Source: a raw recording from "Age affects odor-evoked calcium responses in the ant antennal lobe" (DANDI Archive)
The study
The authors image the antennal lobe of living clonal raider ants (Ooceraea biroi) by volumetric two-photon microscopy, and test whether odour coding differs between two-week-old, nurse-like ants and two-month-old, forager-like ants. Ants received five general odorants, two alarm pheromones or paraffin oil solvent; odorants were at 3% or 48%.

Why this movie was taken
It is one recording of that collection, not chosen for what it shows. A 61-day-old worker (clonal line B; ie1-DsRed, ObirOrco-QF2, 15xQUAS-GCaMP6s) is given 48% isopropanol, a general odorant, triggered from 2.4 to 7.4 s. GCaMP6s reports calcium in Orco-positive olfactory sensory axons in the glomeruli. Right lobe; up is lateral, right anterior. Top: mean of 4 planes 25-70 µm deep; bottom: 85-130 µm; other glomeruli are missed. Left: fluorescence, contrast set separately per row. Right: smoothed dF/F against the first 3 volumes (dark grey none, brighter a rise, black a fall). 40 volumes, 1.21 s apart, 0-47.18 s; 0.385 µm per pixel. Aligned in x and y only: depth shifts can cause flicker or mottling, and bleaching slow dimming.

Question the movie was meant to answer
Does fluorescence in the antennal lobe change around the isopropanol stimulus, and if so where, when and for how long?

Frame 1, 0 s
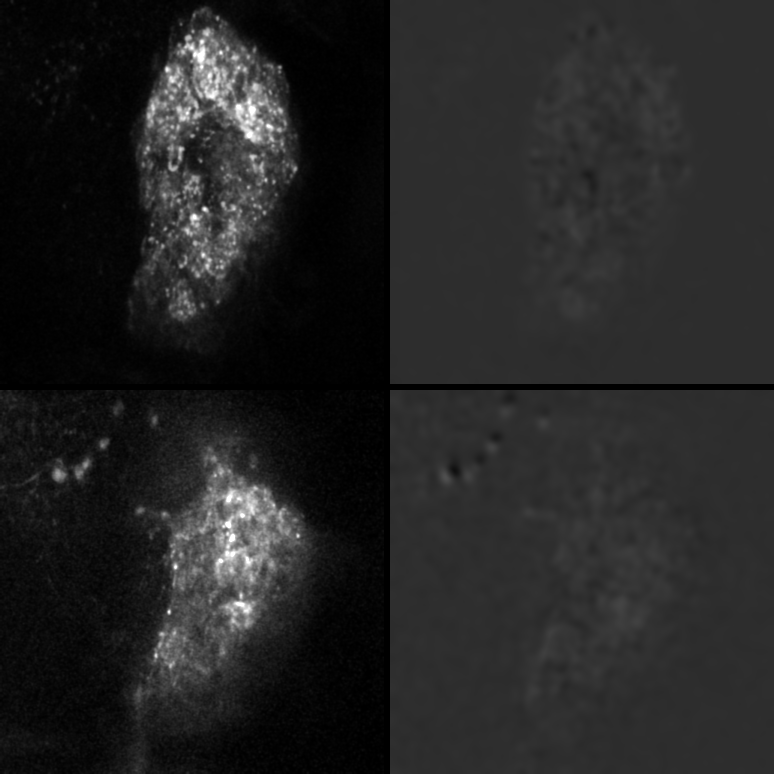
The antennal lobe is the ant's first olfactory relay. Orco-positive sensory neurons in the antenna send axons here, and in insects generally, axons sharing a receptor type converge on the same glomerulus, where they contact projection neurons and local interneurons. Odorant binding opens receptor-Orco channels, spikes travel down the axons, and calcium enters their terminals. GCaMP6s reports that calcium in the sensory axons only, so it shows the lobe's input, with a slow decay that outlasts the spiking.

Isopropanol delivery is triggered at 2.4 s, at a high dose. The test is whether it recruits a few glomeruli or many, and how long their calcium stays raised.

The axons have not yet been stimulated. Resting GCaMP6s outlines densely packed, speckled terminals in both slabs, grouped into rounded clusters that are probably glomeruli. The darker centre of the shallower slab probably holds few labelled axons. The dF/F maps are nearly flat with faint mottling, as they must be when this volume helps define the baseline, so they do not show that the axons are silent. Bead-like labelled structures posterolateral to the deeper lobe, possibly varicosities or cell bodies, show paired light and dark spots, which suggests slight movement rather than calcium change.

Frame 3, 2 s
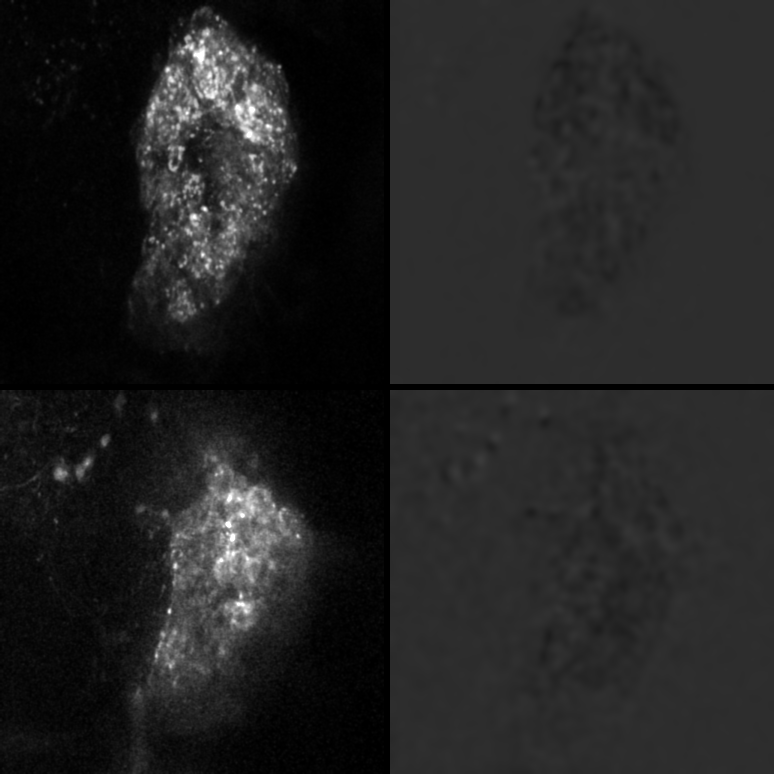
The sensory axons still show no odour response, and none is expected yet: isopropanol is only now being triggered, and it still has to travel to the antenna, bind receptors and drive spikes down to the terminals. No glomerulus stands out in either slab, and the same speckled terminals persist.

GCaMP6s signal has slipped very slightly across the whole lobe, from just above baseline to just below it. Because these three volumes themselves make up the baseline, a small steady decline would produce exactly this pattern. A loss this diffuse probably reflects bleaching or a slight depth shift, rather than inhibition of particular receptor neurons, which should darken individual glomeruli. A small lobe-wide fall in resting calcium cannot be excluded.

The paired light and dark spots on the bead-like structures have changed arrangement and weakened, which supports the earlier reading of movement. This wobble sets the noise level that a real response must exceed.

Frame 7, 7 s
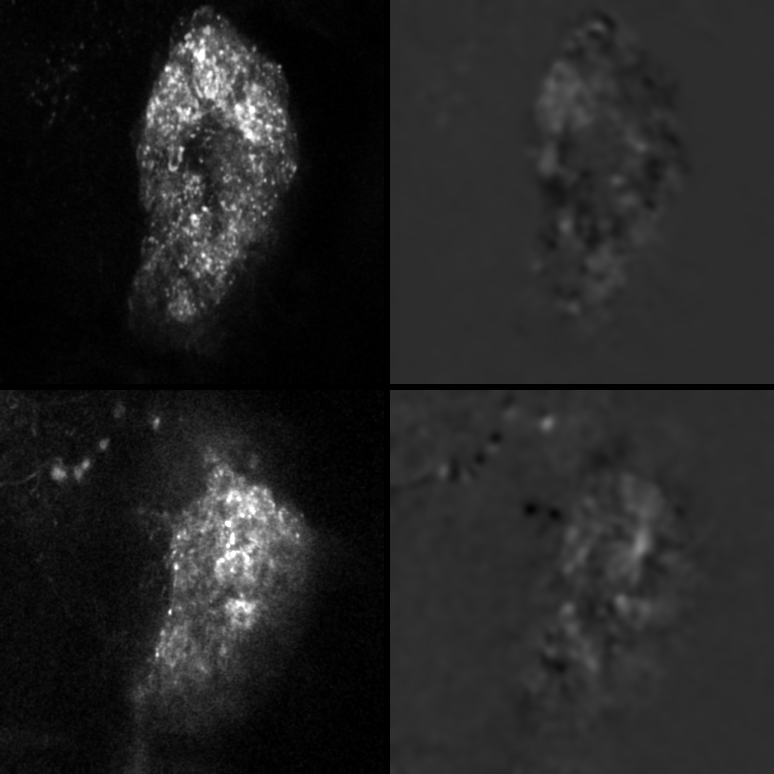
Some sensory axons are probably starting to respond to isopropanol. Both slabs stay near baseline until about 5 s. Calcium signal then climbs through 6 s to its highest so far at 7 s, in patches: the posterolateral part of the shallower slab, already about 12% above baseline at 6 s, and an anterolateral focus in the deeper one, which rises from about 17% at 6 s to 50% at 7 s, with weaker posterior and medial spots. A lag of about 3 s after the trigger would fit odour delivery plus the gradual build-up of calcium-bound GCaMP6s during sustained spiking. A second isopropanol recording from the same ant raises both main sites at the same time, which supports selective recruitment of receptor types. With 3-hexanone the posterolateral patch stays flat, so movement common to every stimulus does not explain it.

The tissue is moving too. Two beads beside the deeper lobe start dimming by about 4 s, before any terminals respond, and terminals posteromedial to the shallower lobe's dark centre fall from about 5 s. The same terminals and the bead farther from the lobe also dim in the 3-hexanone recording, so a depth shift near stimulus onset is likelier than isopropanol-driven inhibition.

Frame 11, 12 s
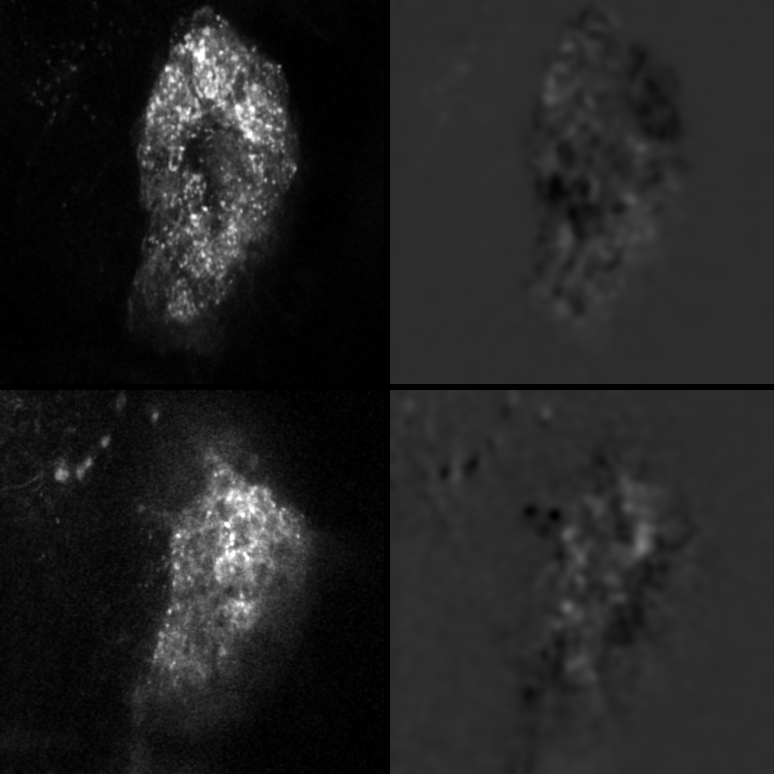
The sensory axons reach their peak calcium at about 10 s, some 2 s after the odour trigger ends, and then begin to recover. In the deeper slab the rise is broad at that moment: GCaMP6s is more than 10% above baseline over nearly a third of the labelled area, and the anterolateral focus, roughly 10 µm across, stands about 60% above baseline before falling to about 43% by 12 s. Its fixed place and smooth course suit a recruited glomerulus, and a second isopropanol recording from this ant peaks at the same spot. Much of the posterior and medial brightening around it is not repeated there, so part of the breadth may come from movement.

In the shallower slab the posterolateral patch is highest at 7 to 9 s and mostly lost by 12 s, although its brightest core stays raised; anteromedial terminals join at about 20% from 8 to 10 s, but they too are not clearly repeated. Lingering odour and slow GCaMP6s decay could both delay recovery.

The beads' light-dark pattern is alike at 7, 10 and 11 s and differs at 8 and 12 s. An anteromedial patch of the deeper slab brightens and dims in step with it, so that patch probably reflects movement. The posteromedial dark spot of the shallower slab has deepened to about 20% below baseline, and darkening spreads anteriorly in both slabs; movement or bleaching could cause either.

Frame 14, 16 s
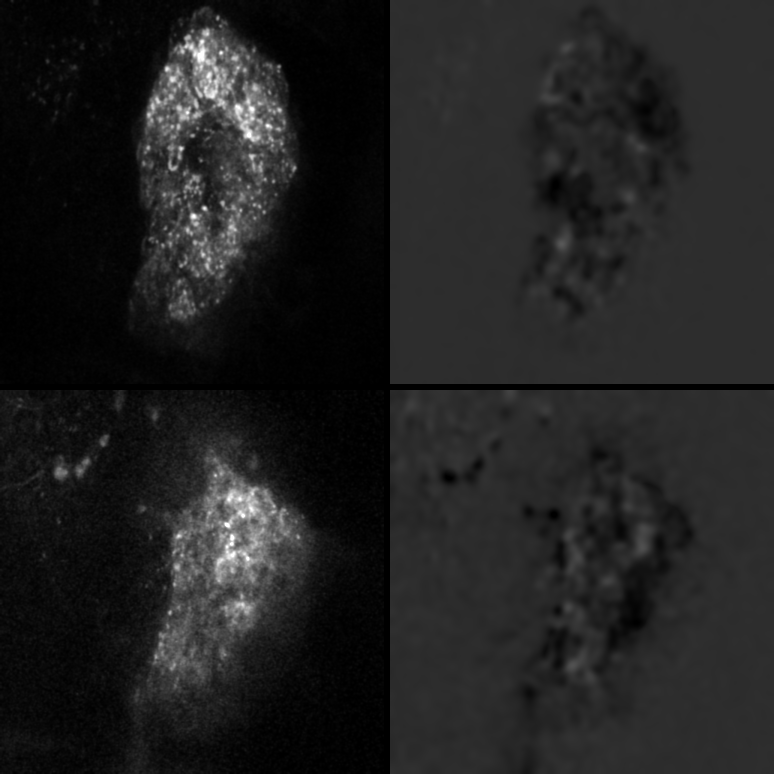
The sensory axons continue to recover, and little of the probable isopropanol response remains. In the deeper slab, the anterolateral focus keeps its place but weakens steadily from 12 to 16 s. This fading, up to about 9 s after odour delivery stops, suits a recruited glomerulus losing calcium slowly, perhaps with lingering odour; GCaMP6s decay alone would probably be faster. Weaker posterior and medial patches in that slab persist with less contrast, while in the shallower slab the posterolateral rise is almost gone.

Much of the lobe now sits below baseline, most clearly in an anterior patch of the deeper slab that is darkest at 16 s. Inhibited terminals could look like this, but the beads outside the lobe have also turned mostly dark rather than paired light and dark, and a thin dark rim follows the lobe's anterolateral edge at 13 and 15 s. Shared dimming favours a depth shift plus bleaching, which may also contribute to the focus's decline.

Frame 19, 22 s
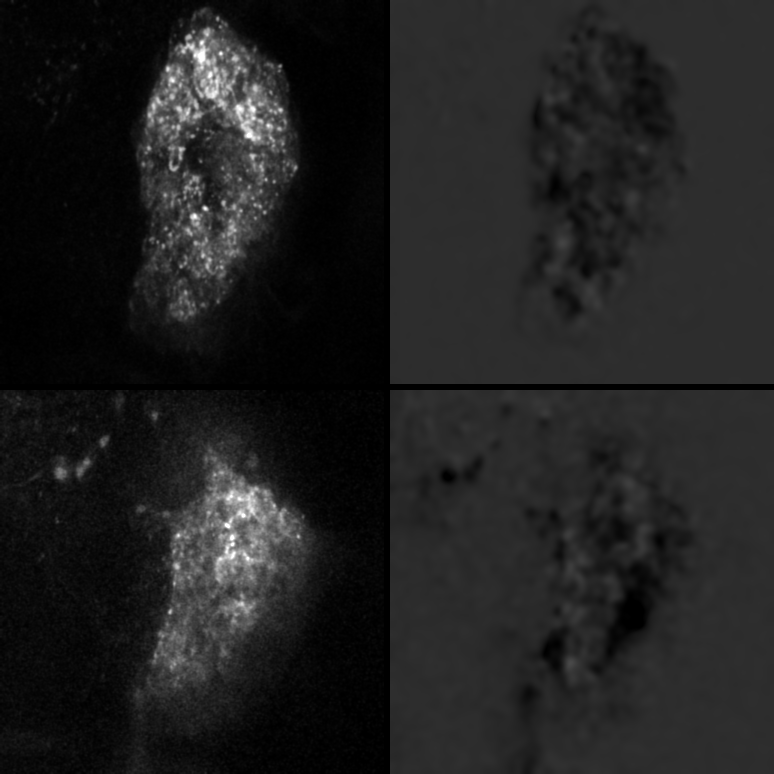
The sensory axons have largely lost the isopropanol-associated calcium rise. The anterolateral focus of the deeper slab, the candidate recruited glomerulus, levels off at about 20% above baseline from 16 to 19 s, then falls to about 6% by 22 s. Such a plateau outlasts ordinary GCaMP6s decay and would fit lingering odour or continued firing, if depth is stable. No clear raised patch remains in the shallower slab, which sits mostly below baseline, probably from bleaching or depth shift.

The main change is now a loss of signal: the dark anterior patch of the deeper slab, more exactly anteromedial, deepens at 17 s, eases at 18 to 19 s and is darkest at 22 s. A cluster of terminals there is also visibly dimmer than at 16 s. Reduced spontaneous firing or, as known in Drosophila, GABA receptors on sensory terminals (PMC4994068) could lower terminal calcium. However, a posteromedial edge spot and the bead-like structures also darken at 22 s, favouring movement, and this ant's second isopropanol recording shows no comparable anteromedial loss at this time. Against a simple worsening shift, the beads nearest the lobe, which had faded, are clearer again. Odour-driven suppression is therefore unlikely, though not excluded.

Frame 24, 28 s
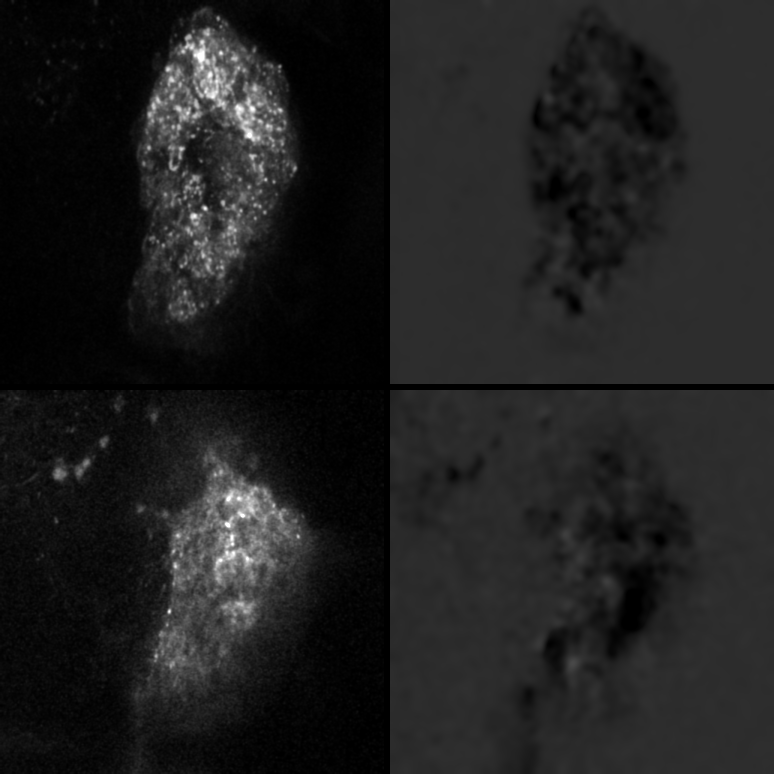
The sensory axons show no renewed odour response, and the isopropanol-associated calcium rise is now gone. The anterolateral focus of the deeper slab, the candidate glomerulus, flickers up slightly at 23 s, then sinks below baseline with its surroundings by 28 s.

GCaMP6s signal instead keeps slipping in both slabs, mostly gradually, to about 12% below baseline on average by 28 s, as bleaching would produce. The loss is uneven, though: the anteromedial patch of the deeper slab stays 20 to 30% down throughout, as do terminals posteromedial to the shallower lobe's dark centre, while a small patch at its medial end and an anterolateral area deepen. The beads outside the lobe partly recover at 24 s while the anteromedial patch stays dark, so bead-like wobble alone does not explain it. Suppression of some terminals remains possible, but the medial-end and posteromedial losses are about as large when this ant smells 3-hexanone, so they are not specific to isopropanol. Puncta along the deeper lobe's posterior edge have also sharpened by 28 s, which makes slow depth drift, together with bleaching, more likely.

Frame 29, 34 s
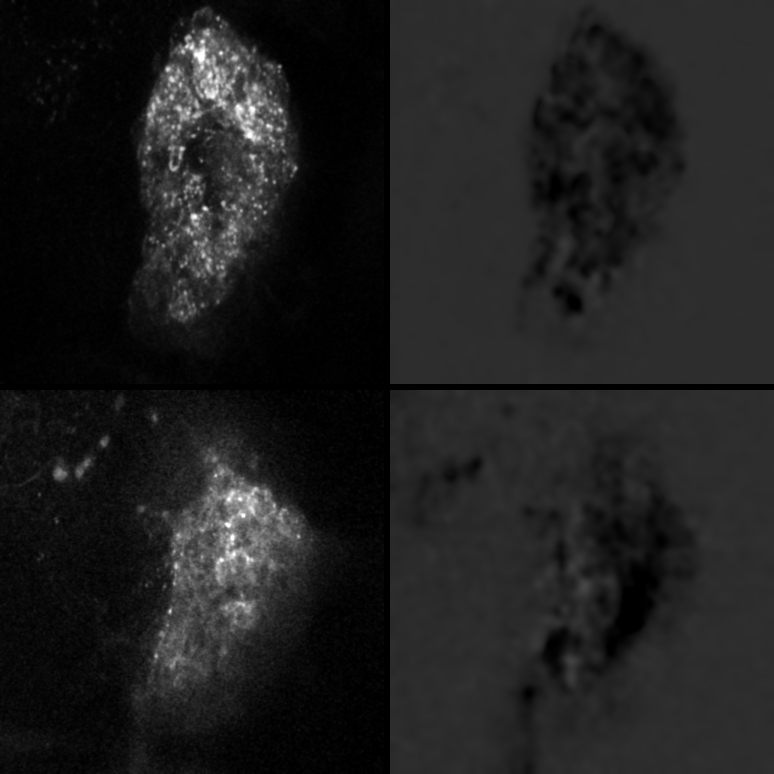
The sensory axons show no delayed odour response; the loss of signal along the deeper slab's anterior side continues and broadens. Its anteromedial dark patch breaks up at 29 s, just as terminals near the posterior edge brighten, but is back by 30 s and widens along the anterior margin by 34 s, where the terminals look dimmer than at 28 s.

A brief depth shift or tilt of the lobe fits that reversal better than a calcium transient. The fine pattern of terminals across the deeper slab rearranges at 29 s and returns within one volume, whereas GCaMP6s, with half-decays of about 0.4 to 1.8 s in mouse cortex (PMC4177405), would often leave a tail. The patch is therefore sensitive to movement, although not in step with the beads. Puncta on the posterior edge, sharp at 28 and 29 s, have also dimmed by 34 s, so the imaged depth is still changing. Slow suppression of anteromedial axons could lie beneath this, but cannot be separated from drift.

In the shallower slab, two neighbouring clusters of terminals posteromedial to the dark centre drop sharply at 30 s and recover over the next volume, one to about its former level and the other to its standing loss, probably as the same disturbance passes. The anterolateral dark area has partly eased while the small patch at the medial end persists, so the loss there is not progressing uniformly as bleaching alone would.

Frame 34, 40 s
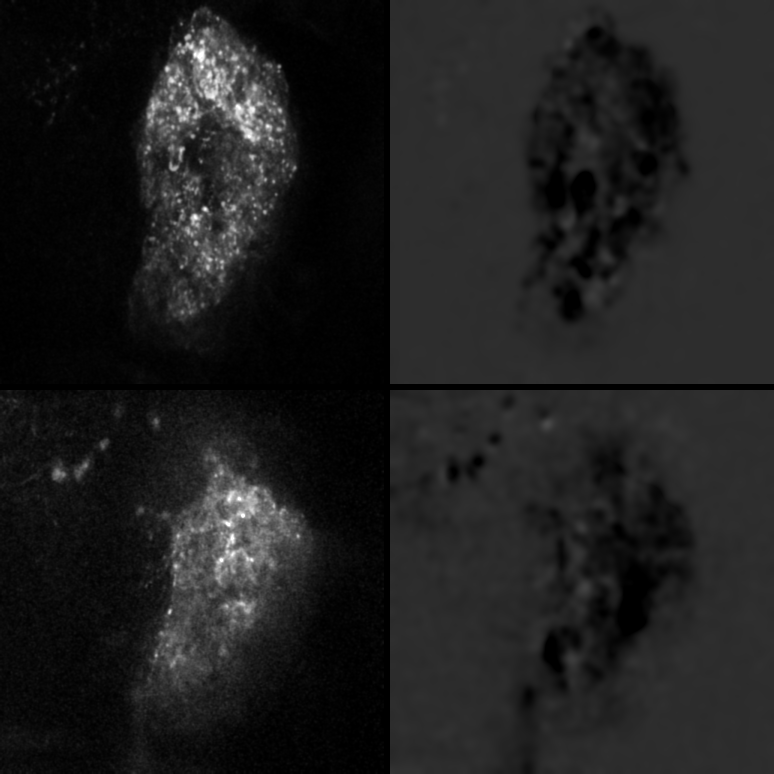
The sensory axons show no return of the isopropanol response. What changes is a further, patchy loss of signal, now mainly in the shallower slab. Rounded dark spots sharpen there at 39 s and deepen by 40 s, and the puncta clusters beneath two of them, one just posteromedial to the lobe's dark centre and one near its medial end, are dimmer than at 34 s. The clusters are probably glomerulus-sized, so reduced firing or presynaptic inhibition of particular axon types could look like this. These sites are not newly affected, however: the medial-end cluster has been losing signal since about 13 s, and the cluster near the dark centre dipped briefly at 30 s beside a neighbour that has stayed dark since about 8 s.

The 40 s dip also coincides with a disturbance of the deeper slab, whose broad anteromedial dark patch fragments into fine mottling at 39 s and re-forms at 40 s. That one-volume reversal repeats the 29 s event, again with the shallower dip one volume later, and fits tissue movement better than calcium. The shallower spots outlast the deeper reversal; a depth shift could do this, and the beads outside the lobe also remain dark.

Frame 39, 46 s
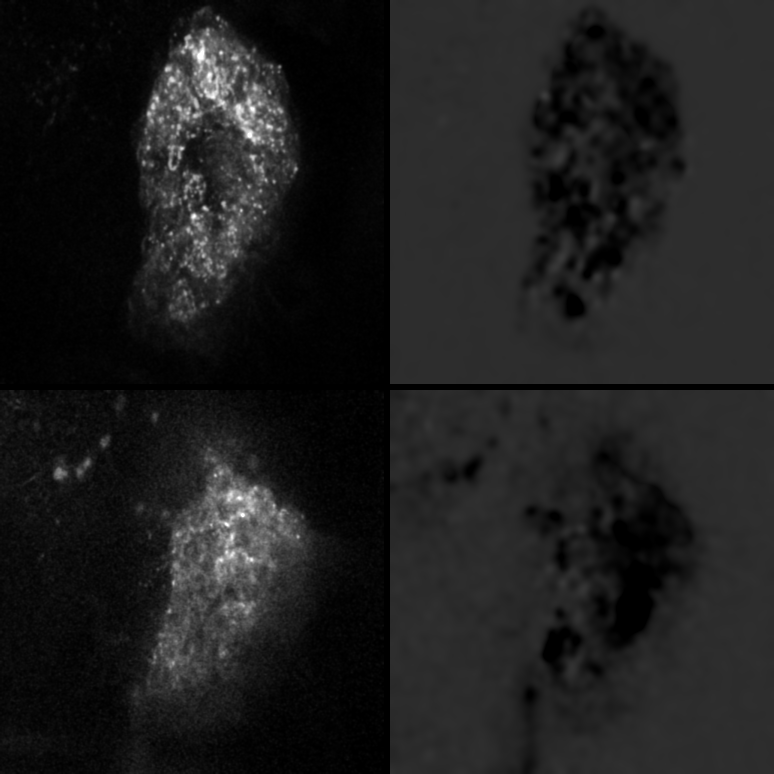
The sensory axons end the recording with no second isopropanol response, and most of the sharp losses seen in the shallower slab at 40 s prove to be brief. By 41 s the cluster of puncta beside the lobe's dark centre has returned to its earlier level and is clearly visible again, so the lasting depth shift suggested earlier does not explain its dip, while its neighbour stays about a third below baseline. Several separate spots ease together within one volume, which fits tissue moving out of and back into the imaged planes better than independent inhibition of several axon types.

GCaMP6s signal then sinks again, gradually, from 44 to 46 s in both slabs. The anteromedial terminals of the deeper slab stay dark throughout and the loss spreads along the anterior side, while the small spot at the shallower lobe's medial end also persists. Bleaching plus drift probably dominates; lasting local suppression is possible but unsupported, because the medial-end spot falls as far in this ant's 3-hexanone recording. The only likely odour response is therefore the patchy rise that began at about 6 s and had gone by about 22 s.

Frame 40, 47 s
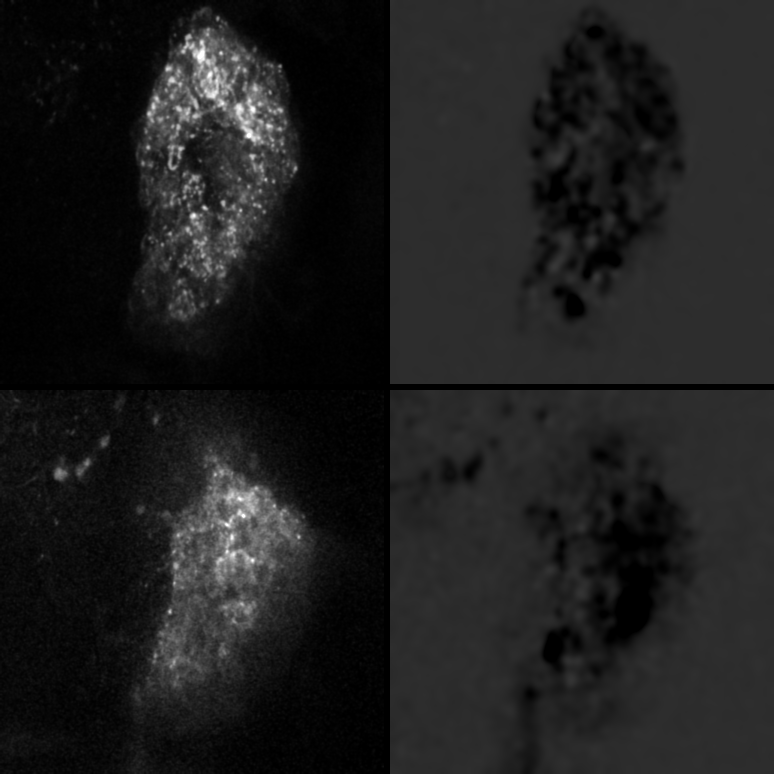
The sensory axons do not visibly change their activity in this last volume, and no terminals rise clearly above baseline in either slab, so the recording ends without a late or rebound response to isopropanol.

The deeper slab's anteromedial terminals end about 44% below baseline, against 16 to 18% for the slabs as a whole; a posteromedial spot and the medial end of the shallower lobe are also well down. The loss along the deeper lobe's anterolateral margin partly eases within this one volume, while rounded outlines of puncta, probably glomerular borders, look slightly clearer near its middle. That combination suggests another small depth shift rather than recovering calcium, so part of the anterior spread noted at 46 s was probably movement too. The posteromedial spot and medial end fall about as far in this ant's 3-hexanone recording, and its second isopropanol recording loses only about 28% at the anteromedial site. None of these losses therefore tracks isopropanol, which leaves slow drift and local bleaching as the likeliest causes, with suppression not excluded. A solvent-only trial in the same ant would still help. The likely response remains patchy and transient, from about 6 to 22 s.

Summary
Orco-positive sensory axons carry odour signals from the antenna to the antennal lobe, where GCaMP6s reports calcium in their terminals. Odorant binding makes the neurons spike, and calcium then enters the terminals. At 0-5 s the axons showed resting fluorescence with no clear response. From about 6 s, calcium very probably rose in patches: the posterolateral part of the shallower slab and an anterolateral focus in the deeper one, which peaked about 60% above baseline near 10 s. Both sites rise again in this ant's second isopropanol recording, which supports selective recruitment of receptor types. The shallower patch was fading by 12 s and almost gone by 16 s. The deeper focus fell to about 20% at 16-19 s and was near baseline by 22 s.

Signal then sank to 16-18% below baseline across both slabs, most strongly in anteromedial terminals of the deeper one, and no second response followed up to 47 s. Brief reversals at 29-31 s and 39-41 s fit tissue movement better than calcium. Bleaching and depth drift probably explain most of the slow loss.

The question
Largely answered for where and when. Fluorescence changes around the stimulus, and a patchy rise very probably reports an axonal response to isopropanol. It begins at about 6 s, is strongest near 7-11 s and ends by about 22 s, outlasting the odour by roughly 12-15 s. The best candidate glomerulus is the deeper slab's anterolateral focus; it repeats at the same place with isopropanol, but this region also brightens with 3-hexanone, so it may be broadly tuned. The shallower posterolateral patch repeats with isopropanol and stays flat with 3-hexanone, so it is the more odour-specific site. The broader brightening of the deeper slab at 10 s repeats only partly, and tissue movement starts at about 4 s, so the full extent is uncertain. The later losses (22, 40 and 47 s) cannot be assigned to odour. There is no solvent control here, and some glomeruli are missed.

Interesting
1. The anterolateral focus recovers more slowly than the shallower posterolateral patch, in both isopropanol recordings. Receptor types may differ in how long they keep firing, or odour may linger at the antenna. Confidence is moderate, because drift and the fading baseline distort decay, and the patch's brightest core also fades slowly. Repeated pulses, antennal recordings and measured odour concentration would test it.

2. Several sites darken whatever the odour. Terminals posteromedial to the shallower lobe's dark centre fall from about 5 s, and its medial end and a posteromedial spot in the deeper slab fall later, each with isopropanol and with 3-hexanone. A shift in depth near stimulus onset plus bleaching is the likeliest cause; inhibition common to both odours is possible. Solvent trials, three-dimensional registration and a calcium-insensitive reference marker would separate these.

3. In the deeper slab, puncta form a rounded outline, clearest at 47 s. Sensory terminals may concentrate at the glomerular rim, as in most honeybee glomerular groups (T1-T3, PMC3807565), leaving the core to other neurites. Confidence is moderate for the outline, low for its meaning. Higher-resolution imaging with synaptic and projection-neuron labels would test it.

